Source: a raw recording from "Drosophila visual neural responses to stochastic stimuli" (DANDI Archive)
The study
The authors alter ion channel expression in single cell types of the fly motion-detection circuit and ask how the timing of excitatory and inhibitory inputs sets the speed tuning of direction-selective T4 (light edges) and T5 (dark edges) cells. Mi1 is an excitatory input to T4.

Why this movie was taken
To record T4/T5 activity in a living female fly with RNAi against the potassium channel slowpoke in Mi1. Other recordings include the same RNAi in Tm3 and genetic controls. T4 and T5 express GCaMP6f (brighter when calcium rises), imaged by two-photon in the optic lobe (930 nm). Left: fluorescence, fixed contrast. Right: dF/F against each pixel's 25th percentile, -43% (black) to +781% (white). The clip is the first 780 of 12762 raw frames, 4 averaged per frame: 195 frames, 0 to 59.69 s at the stated 13 Hz (a header says 3 Hz, taken as an error). Visual stimuli were used, but their content and timing here are not stored. Scale and orientation are unknown. Frames appear already motion-corrected, so black margins, edge lines and jumps can be artefacts; horizontal stripes or uniform flicker are probably stray stimulus light. Bleaching is uncorrected.

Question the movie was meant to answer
Does T4/T5 calcium fluorescence change during this minute, and if so where, when and for how long?

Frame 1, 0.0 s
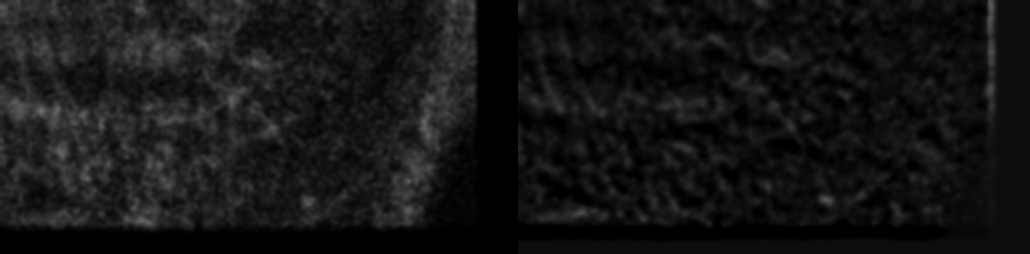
T4 and T5 cells turn changing light into direction signals, and this frame catches them near resting calcium. T4 dendrites in medulla layer 10 and T5 dendrites in lobula layer 1 collect excitatory and inhibitory inputs with different delays and spatial offsets, so each cell responds best to an edge moving one way. In wild-type flies their axons sort by preferred direction into four lobula plate layers. Mi1 excites T4 when light increases. Slowpoke is a calcium-activated potassium channel that helps repolarise the membrane, so knocking it down in Mi1 probably changes the time course of T4's excitation and hence its speed tuning; T5, which takes its dark-edge input from other cells, should be less directly affected.

GCaMP6f in T4/T5 reports calcium that follows depolarisation, with a lag and smoothing. Here it dimly fills bands of neuropil, with a separate strip along the far side; these are probably layered arbors, but I cannot assign them to medulla, lobula or lobula plate, or separate T4 from T5.

Almost all the tissue sits close to its baseline in dF/F, with only weak, scattered texture consistent with noise or slight misregistration, and no group of terminals stands out as active. The bright margin line is a registration edge.

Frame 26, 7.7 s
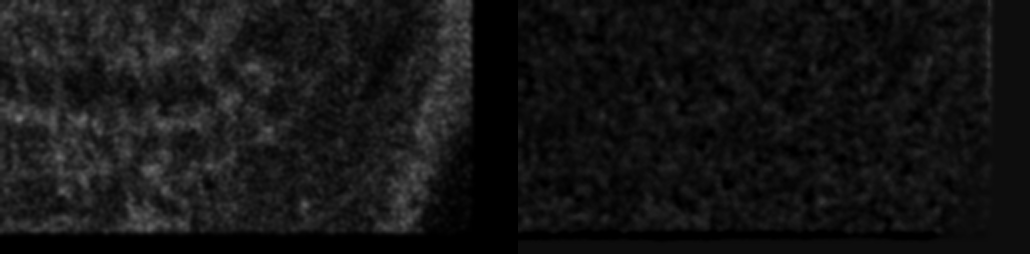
T4 and T5 cells stay near resting calcium over these 7.7 s: the same neuropil bands remain dim, and dF/F ends as faint, even noise. No band or group of terminals holds a rise. The cells probably lack a suitable moving edge: the uniform background, which would carry stray light from a stimulus screen, is steady, so the screen's overall brightness is probably not changing.

The one brief exception is a thin, curved process, perhaps a neurite, at the edge of the imaged neuropil. It brightens at 3.4 s while the tissue is still in place, peaks at 3.7 s and has largely faded by 4.6 s, holding its position relative to the surrounding tissue. That favours a short calcium transient in one process, perhaps spontaneous, although a small focus shift is not excluded. The brain also moves sideways at 3.7–4.0 s, and this accounts for the streaks across the tissue and the bright rim along the far strip. The texture at 0.0 s likewise looks like misregistration rather than activity.

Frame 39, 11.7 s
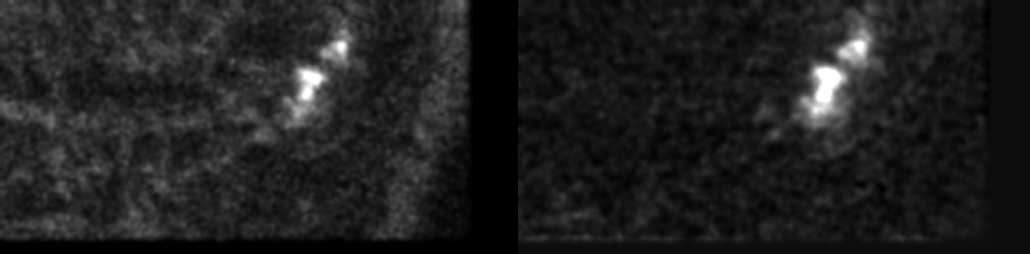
T4 and/or T5 cells now produce the first clear calcium response of the recording, strong and confined to a small group of arbors. Tissue between the layered bands and the far strip, dim until 10.5 s, brightens at the field edge at 11.1 s. By 11.7 s, two compact clusters deeper along the same line glow with a several-fold rise in GCaMP6f, while the first site has largely dimmed.

The active site therefore shifts along the neuropil in about 0.6 s. Neighbouring T4/T5 cells view neighbouring points in space, so an edge crossing their receptive fields would recruit them in this order. The background supports this: from about 7.5 s it climbs by the same amount over bright tissue, dim tissue and the empty corner beyond the strip, as stray light from a brightening screen would. A light edge is probably sweeping across the view, which would make T4 the likelier responder. The clusters are probably axon terminals in one lobula plate layer, which I cannot confirm.

The far strip rises weakly and briefly at 8.0–8.6 s, as this brightening begins, then returns almost to baseline. The bands stay near baseline. One response cannot reveal the effect of slowpoke knockdown.

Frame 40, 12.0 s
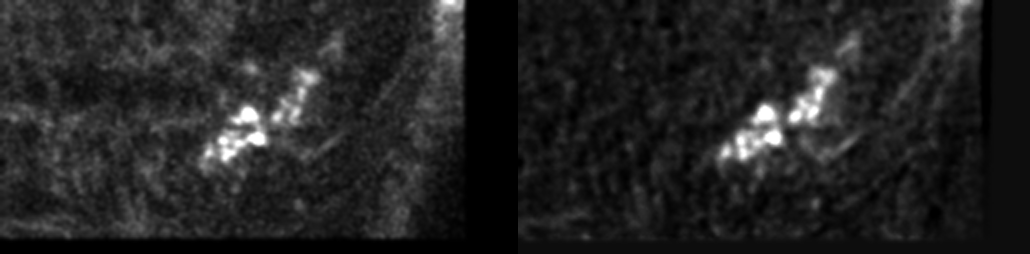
T4 and/or T5 calcium activity has travelled further along the same line of neuropil, recruiting new arbors as those active earlier fall back. Within 0.3 s a fresh group of bright puncta appears beyond the 11.7 s clusters, the cluster nearest the field edge has nearly faded, and the middle one has thinned to a few puncta. This continued order supports a moving edge crossing neighbouring receptive fields in turn. The fast fading suggests each cell is driven only briefly, since GCaMP6f itself takes a few hundred milliseconds to decay.

The activity now resolves into separate, compact spots, probably individual boutons or clustered axon terminals.

The far strip has started a second response: fluorescence at its field-edge end doubles while the rest of it is still quiet, and thin processes running between the strip and the active terminals brighten too. The tissue shifts slightly, but far too little to double the strip's signal. The strip is probably a dendritic layer and the thin processes T4/T5 axons or cell-body fibres, so input, wiring and output of this motion response may all be in view. The layered bands remain near baseline.

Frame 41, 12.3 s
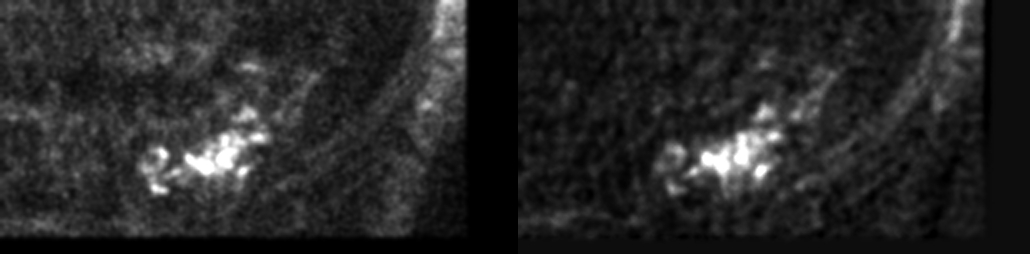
The wave of T4 and/or T5 calcium keeps moving along the same line of neuropil, and terminals at its front now rise as those behind it fall. Over 0.3 s a new loop of puncta lights up beyond the previous front and the arbors just behind it become the brightest, while the group on the field-edge side, strong at 12.0 s, falls to a weak signal. Two puncta from 12.0 s hold their positions and only dim, so the travel is one set of terminals after another being activated, rather than lit tissue sliding through the field. This again fits an edge sweeping across neighbouring receptive fields, each site staying bright for only a few frames.

The far strip responds in the same way. Its field-edge end is now at its brightest and the rise has spread along it, so calcium travels down the strip alongside the terminal wave. Parallel travel in two neuropils is what their shared map of visual space predicts: T4 axons keep the retinotopic order between medulla and lobula plate [PMC6797552]. The thin processes between strip and terminals remain bright, which suggests activity in the fibres joining the two. A faint rise may be starting in the upper layered band.

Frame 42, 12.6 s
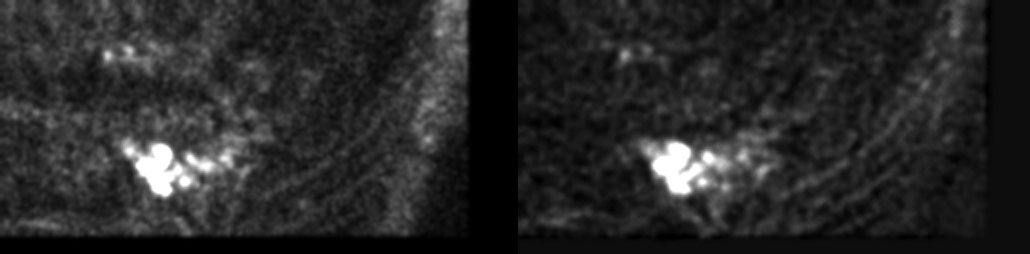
The wave of T4 and/or T5 calcium has reached the terminals that were only starting to respond 0.3 s ago. The faint loop of puncta ahead of the earlier front is now the brightest site, a compact cluster saturating the display, while the arbors that peaked at 12.3 s have shrunk to a few dimming puncta. Each group thus rises and largely falls within two or three frames, so depolarisation at each site is probably brief, with GCaMP6f decay accounting for part of the tail. The rise at the loop's own position again favours successive recruitment over sliding tissue.

A weaker group of puncta also brightens in the upper layered band, roughly level with the front and well above the noise. These could be arbors of T4/T5 cells that view the same part of space but are less well matched to the stimulus.

The far strip's response is moving on as well: its field-edge end has fallen to half its peak while stretches further along are still rising. The thin processes beside it stay bright. This is the pattern of a travelling response, not of tissue movement.

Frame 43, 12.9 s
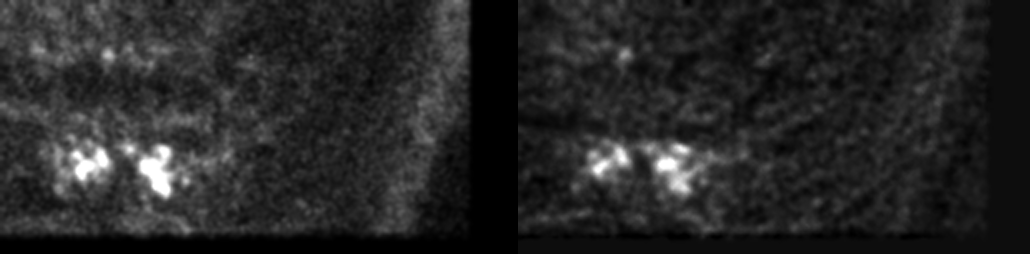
The wave of T4 and/or T5 calcium has moved on to another group of terminals in the same direction. Ahead of the cluster that saturated at 12.6 s, tissue that was near baseline now holds a second cluster of bright puncta. The older cluster keeps its position and outline but has dimmed into separate spots, and the puncta trailing it have almost returned to baseline. The far strip is also fading toward rest, evenly along the stretch that responded.

A narrow dim gap separates the two clusters. The tissue there carries resting GCaMP6f much like its neighbours, so it probably belongs to cells that this stimulus barely drives rather than being unlabelled. Either side of it, peak time changes steadily along the path, as a smoothly moving edge would produce.

In the upper layered band, one of the puncta from 12.6 s persists and fainter brightening now appears further along in the direction of travel. The band is therefore probably carrying a weaker wave of its own, level with the main front, as expected if its arbors view the same part of space.

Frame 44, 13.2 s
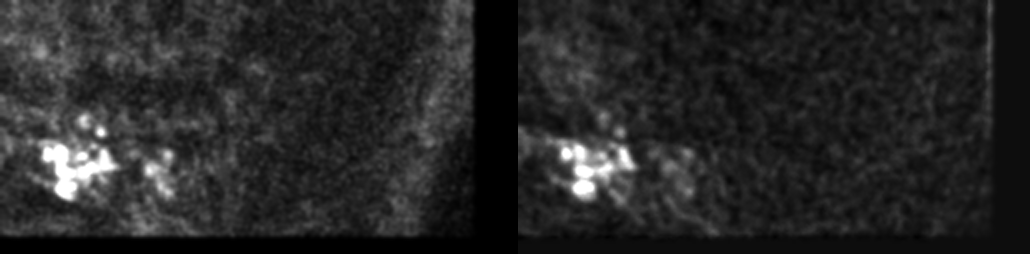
T4 and/or T5 calcium has advanced again, with terminals beyond the 12.9 s front now responding most strongly. Several puncta that were near baseline 0.3 s ago now saturate the display, the nearest puncta of the previous front stay bright at almost the same positions, and the cluster behind them, very bright at 12.9 s, has dimmed to faint spots in place. The rise in new terminals alongside held ones again indicates sequential recruitment. The two groups overlap in time, probably because neighbouring columns are driven close together and GCaMP6f decays slowly enough to bridge them.

Two separate puncta also appear between this group and the layered bands. They could be boutons in an adjacent layer or parts of the active axons, but the field has shifted slightly, so a focus change may contribute.

In the upper layered band, the 12.9 s punctum has faded and the brightening has moved on toward the field edge. The weaker response there thus travels in the same direction as the main wave and stays level with it, which strengthens the reading of a second layer viewing the same edge.

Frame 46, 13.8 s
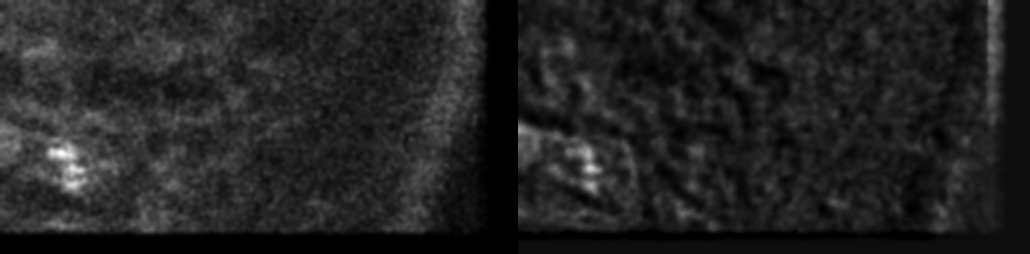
The wave of T4 and/or T5 calcium is leaving this field. Over 0.6 s the terminals at the 13.2 s front fade roughly in place. The puncta on the trailing side drop first, by 13.5 s, while the leading ones still saturate and fall to a modest signal only by 13.8 s. The fade therefore keeps the order of recruitment, as expected if drive ends at each column in turn and GCaMP6f decay sets much of the tail.

Ahead of the cluster, tissue at the field edge brightens at 13.2 s, is strongest at 13.5 s and is falling by 13.8 s. Once the brain's sideways shift is allowed for, this rise remains, so the next terminals in line are responding as the wave passes out of view.

The weaker wave in the upper layered band keeps pace: its field-edge part also peaks at 13.5 s and is fading by 13.8 s. Two layers thus finish together, consistent with arbors looking at the same edge while differing in how strongly it drives them. The dark line and streaks at 13.8 s are movement.

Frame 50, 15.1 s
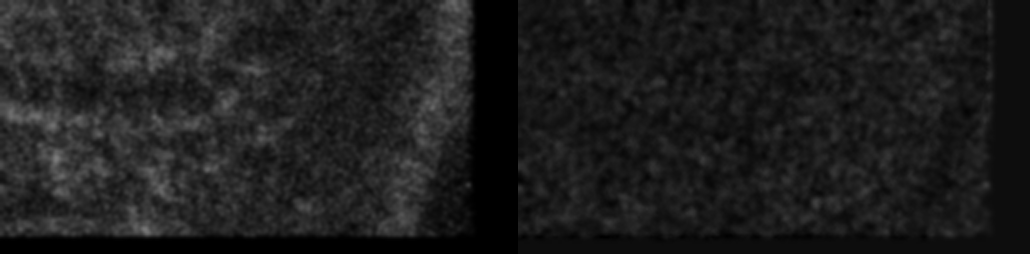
T4 and/or T5 cells have returned to resting calcium, ending a wave that crossed this field in about 3.4 s, from 11.1 to 14.5 s. The last terminals to be recruited dim in place: a few puncta are still weakly raised at 14.2 s, and by 14.5 s dF/F there is almost level with the surrounding noise. They remain faintly visible in raw fluorescence, as expected from resting GCaMP6f. Drive to these terminals has probably stopped, leaving calcium clearance and GCaMP6f decay to set the tail. No terminals rebound or fire again through 15.1 s.

The rise at the field edge and the weaker response in the upper layered band end with it, as they should if all three follow the same passing edge. The background, which had been climbing since about 7.5 s, levels off near 14 s. The light edge has therefore probably finished crossing the screen, and steady brightness alone does not keep these cells active.

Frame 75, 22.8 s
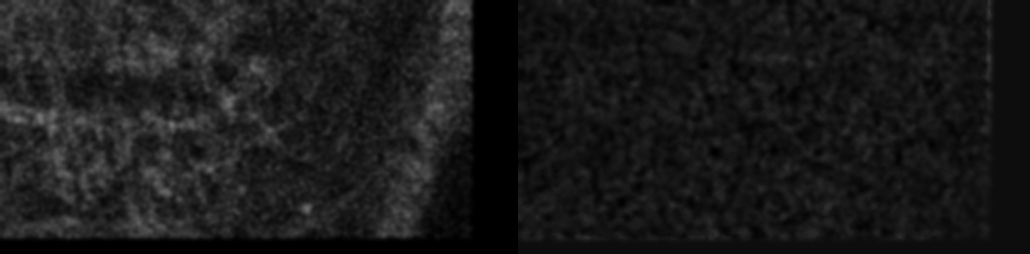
T4 and T5 cells stay near resting calcium for the 7.7 s after the wave. The terminals that carried it, the layered bands and the far strip all remain close to baseline in dF/F, with no site rising in a sustained or ordered way.

The background helps to explain the quiet. It stays high and flat until about 20 s, so the screen was probably evenly bright with no edge moving across it; direction-selective cells that respond to moving edges should then rest. From about 20 s the background begins to fall, which suggests a dark edge is entering the view, but no imaged terminals have responded by 22.8 s. The lack of rebound or repeated firing also suggests that the earlier wave depended on a passing drive rather than on a spontaneous rhythm.

One small punctum near the field edge and the fine processes around the bands look sharper by 22.8 s, but dF/F shows no matching rise. These are probably resting GCaMP6f structures coming slightly into focus; the lines along the margins around 19–20 s are registration edges.

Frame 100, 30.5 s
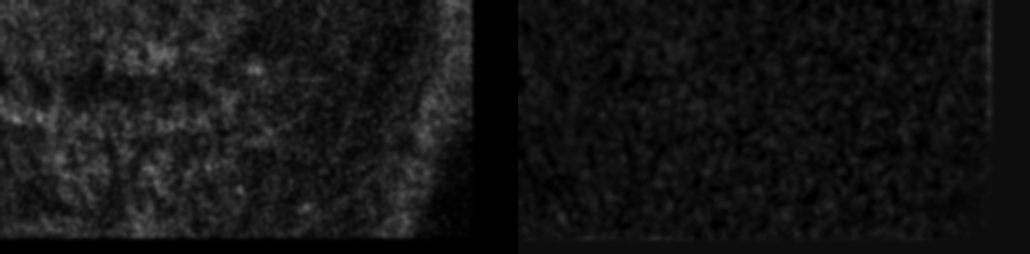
T4 and/or T5 cells produced a weak wave between about 23.4 and 25.2 s, then returned to rest. Its clearest sign is a pair of compact patches at 24.0–24.3 s, one in the upper layered band and one among the terminals that carried the first wave, at nearly the same position along them. Around the lower patch a faint rise runs along the first wave's path in the same order and at about the same pace, from the field edge inward, at roughly a tenth of its strength.

The background is falling from 20 to 26 s, so the screen is probably darkening as a dark edge sweeps by. T5 responds to moving dark edges and T4 to light ones, while both send axons to the layer that matches their preferred direction [PMC5582866]. The same terminals' layer answering weakly here would fit T5 cells driven by a dark edge moving the same way, though the two types share one label.

The far strip, which responded during brightening, does not change. That fits T4 dendrites in medulla layer 10 better than T5 dendrites in the lobula. Tissue movement is slight. By 30.5 s dF/F is flat and the background low.

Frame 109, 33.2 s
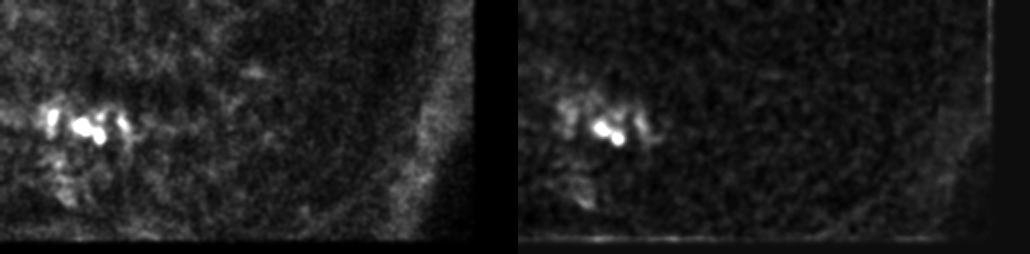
T4 and/or T5 cells begin a second strong response, first in the far strip and then in a layered band. From 32.0 s the strip brightens at its field-edge end, and the rise spreads down its length, reaching its far part by 32.6–33.2 s while the first part fades. At 32.9 s two puncta light up in the band near the opposite field edge, and by 33.2 s a row of puncta glows there, with the middle pair saturating dF/F. The activity is therefore moving inward along the band.

The background starts to climb again at about 31 s, so another light edge is probably entering the view, which favours T4. The strip's early, broad rise as brightening begins, ahead of the terminals, would fit T4 dendrites receiving light-driven input; Mi1 supplies part of this input, but I cannot separate its share.

A weaker patch rises level with the active row, among the terminals that carried the first wave, at about a quarter of the strength they reached then. Those cells probably see the same edge but prefer another direction. Tissue movement is small and does not explain these changes.

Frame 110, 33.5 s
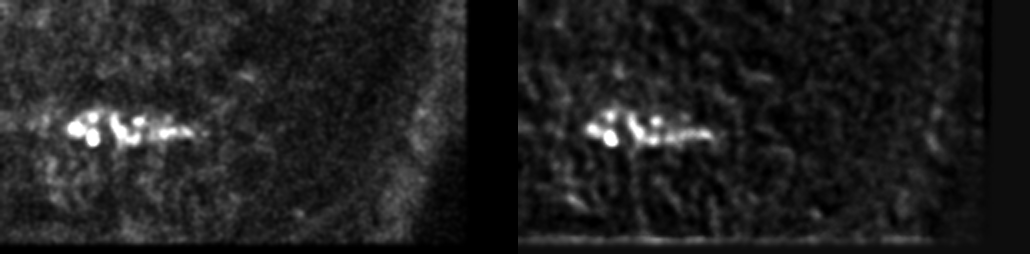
T4 and/or T5 calcium keeps travelling along this band, away from the field edge and toward the far strip. Over 0.3 s the flanking puncta nearest the field edge drop almost to baseline, the middle pair stays saturated, and the flank on the far-strip side brightens strongly. Beyond it, terminals that were near baseline light up as separate puncta and a thin row.

The brain has shifted slightly, adding streaks across dF/F, but the shift runs opposite to the spread, so it cannot produce it. Sequential drive by an edge crossing neighbouring receptive fields is the likeliest explanation. The front covers more tissue per step than the fading side, perhaps because GCaMP6f decays slowly.

The patch among the first wave's terminals has fallen to about half its 33.2 s level, while tissue further along that path is starting to rise. This weaker response may therefore be moving too. The far strip's broad rise is subsiding.

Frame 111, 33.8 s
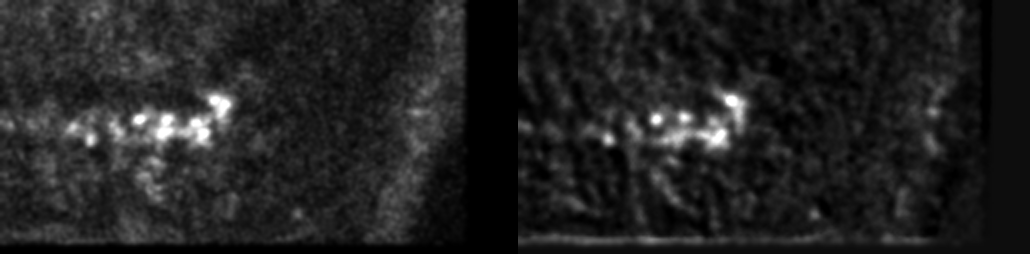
The second wave of T4 and/or T5 calcium has moved on toward the far strip, with terminals at its front now responding most strongly. Over 0.3 s the saturated pair on the trailing side falls to a weak signal and the angled process beside it fades. Beyond the old tip of the row, two groups near baseline at 33.5 s now saturate dF/F. One punctum midway stays bright in place while its neighbour rises, so arbors are being recruited in turn, as in the first wave, with little tissue movement between these two moments.

The foremost punctum lies off the line of the row, joined to it by a short process. It may be another part of the same arbor, or the band may curve here.

Among the first wave's terminals, the weak response has moved on as well: the 33.2 s patch is gone and a new one rises further along, level with the active row. It reaches only about a fifth of the first wave's strength at the same spot. Cells that see the edge but prefer the opposite direction would respond this way, since T4 and T5 suppress motion against their preference without always silencing it.

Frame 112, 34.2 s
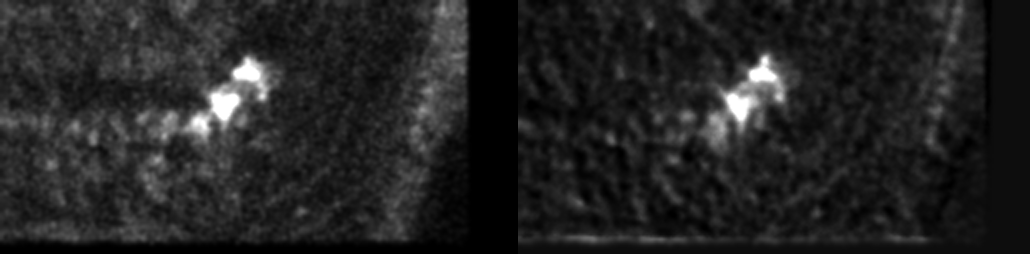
The second T4 and/or T5 wave has moved on to the next terminals, and its path now bends away from the straight row. Over 0.3 s the foremost punctum of 33.8 s grows in place into a compact, saturated cluster. Beyond it, tissue that was near baseline lights up as a second saturated cluster with a thin, weaker branch. The group just behind, saturated at 33.8 s, drops to a diffuse glow at almost the same position, and the rest of the row is nearly back to baseline.

The off-line punctum was therefore the leading edge of the next group to respond, which favours a curving band over a side branch of the earlier arbors. Successive columns probably lie along this curve, so an edge moving steadily across the eye would trace a bent path through the neuropil.

The weak patch among the first wave's terminals is fading too. The far strip now rises again over the half nearer the field edge, while its other end has fallen back. Calcium is thus moving along the strip toward the field edge, the same way the terminal wave is heading and opposite to its travel in the first wave.

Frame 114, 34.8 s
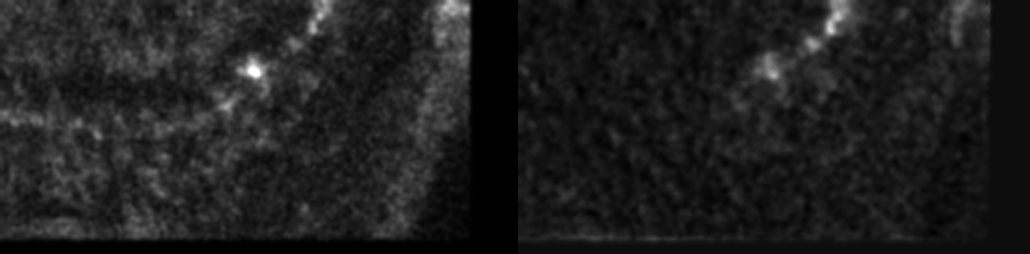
The second wave of T4 and/or T5 calcium continues around the curve and reaches the edge of the imaged field. By 34.5 s the trailing cluster has dropped, while the leading one stays saturated and two faint spots rise ahead of it. By 34.8 s the leading cluster has also largely faded, and activity forms a short row beyond it, strongest where the row leaves the field. The front is therefore probably moving out of view rather than dying.

The terminals between the cluster and the field edge respond more weakly. They may be less strongly driven, partly out of focus, or still rising. By 34.8 s the labelled band at rest runs faintly into this active row, which strengthens the reading of one curving band whose columns are recruited in turn.

The far strip follows in step. Its field-edge end more than doubles in fluorescence at 34.5 s and is falling by 34.8 s, while the rest has faded. In each wave the strip and the terminals are thus crossed in the same order, and the order is reversed between the two waves. The strip responds to both directions, as a layer holding dendrites of all direction subtypes should.

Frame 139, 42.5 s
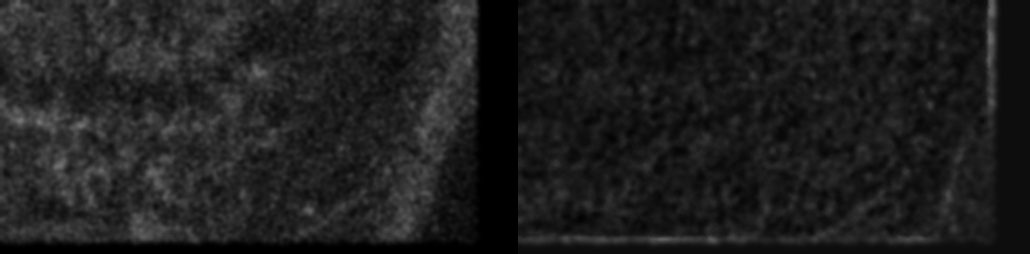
T4 and T5 cells have returned to resting calcium, ending the second wave. Activity at the field edge is still present at 35.1 s, weak at 35.4 s and level with the surrounding noise by 36.0 s. GCaMP6f thus clears within about 1.2 s once drive has stopped or moved past these columns. The band and a punctum at the bend remain faintly visible at baseline dF/F, as expected from resting indicator. The far strip's end near the field edge falls over the same few frames, so dendrite-like and terminal-like sites recover together.

No terminals rebound or start another ordered rise through 42.5 s. The background stops climbing at about 37.5 s and then stays high, so the light edge has probably finished its sweep and left an evenly bright screen. As after the first wave, steady light alone does not drive these cells. The streaks at 37.2 s span the whole tissue, so they are probably brain movement.

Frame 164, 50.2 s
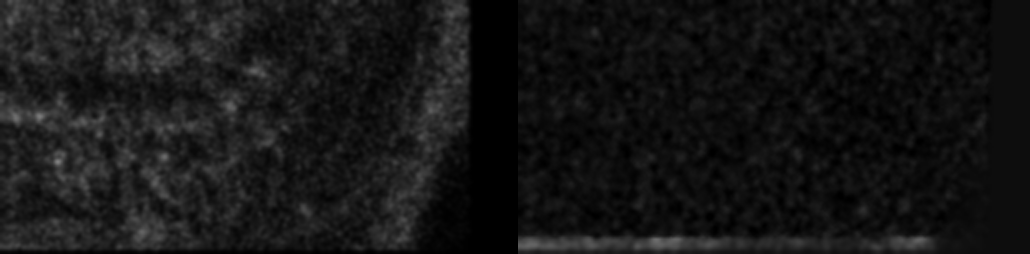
T4 and/or T5 cells carry a weak third wave along the band that carried the second, in the same direction. It starts at the field edge at 44.9 s, passes the middle of the row at 45.5–46.2 s and reaches the bend and beyond by 46.8 s. Its pace matches the second wave's, but its rise is only about a sixth as strong, so single moments show little more than a faint patch. The steady advance over seven successive frames is hard to produce by focus or movement.

The background falls from about 44 to 50 s, as it would if a dark edge were sweeping across the screen. A dark edge moving the same way as the second light edge should excite T5 cells with the same preference, and T5 axons share the layer with matching T4 axons. The far strip, bright during both strong waves, stays at baseline here, which again suits T4 dendrites that ignore dark edges. T5 as the responder remains a guess, because both types carry the same indicator.

Streaks at 43.4–43.7, 44.9, 48.0 and 48.9 s fill the tissue and are brain movement. By 50.2 s dF/F is even again.

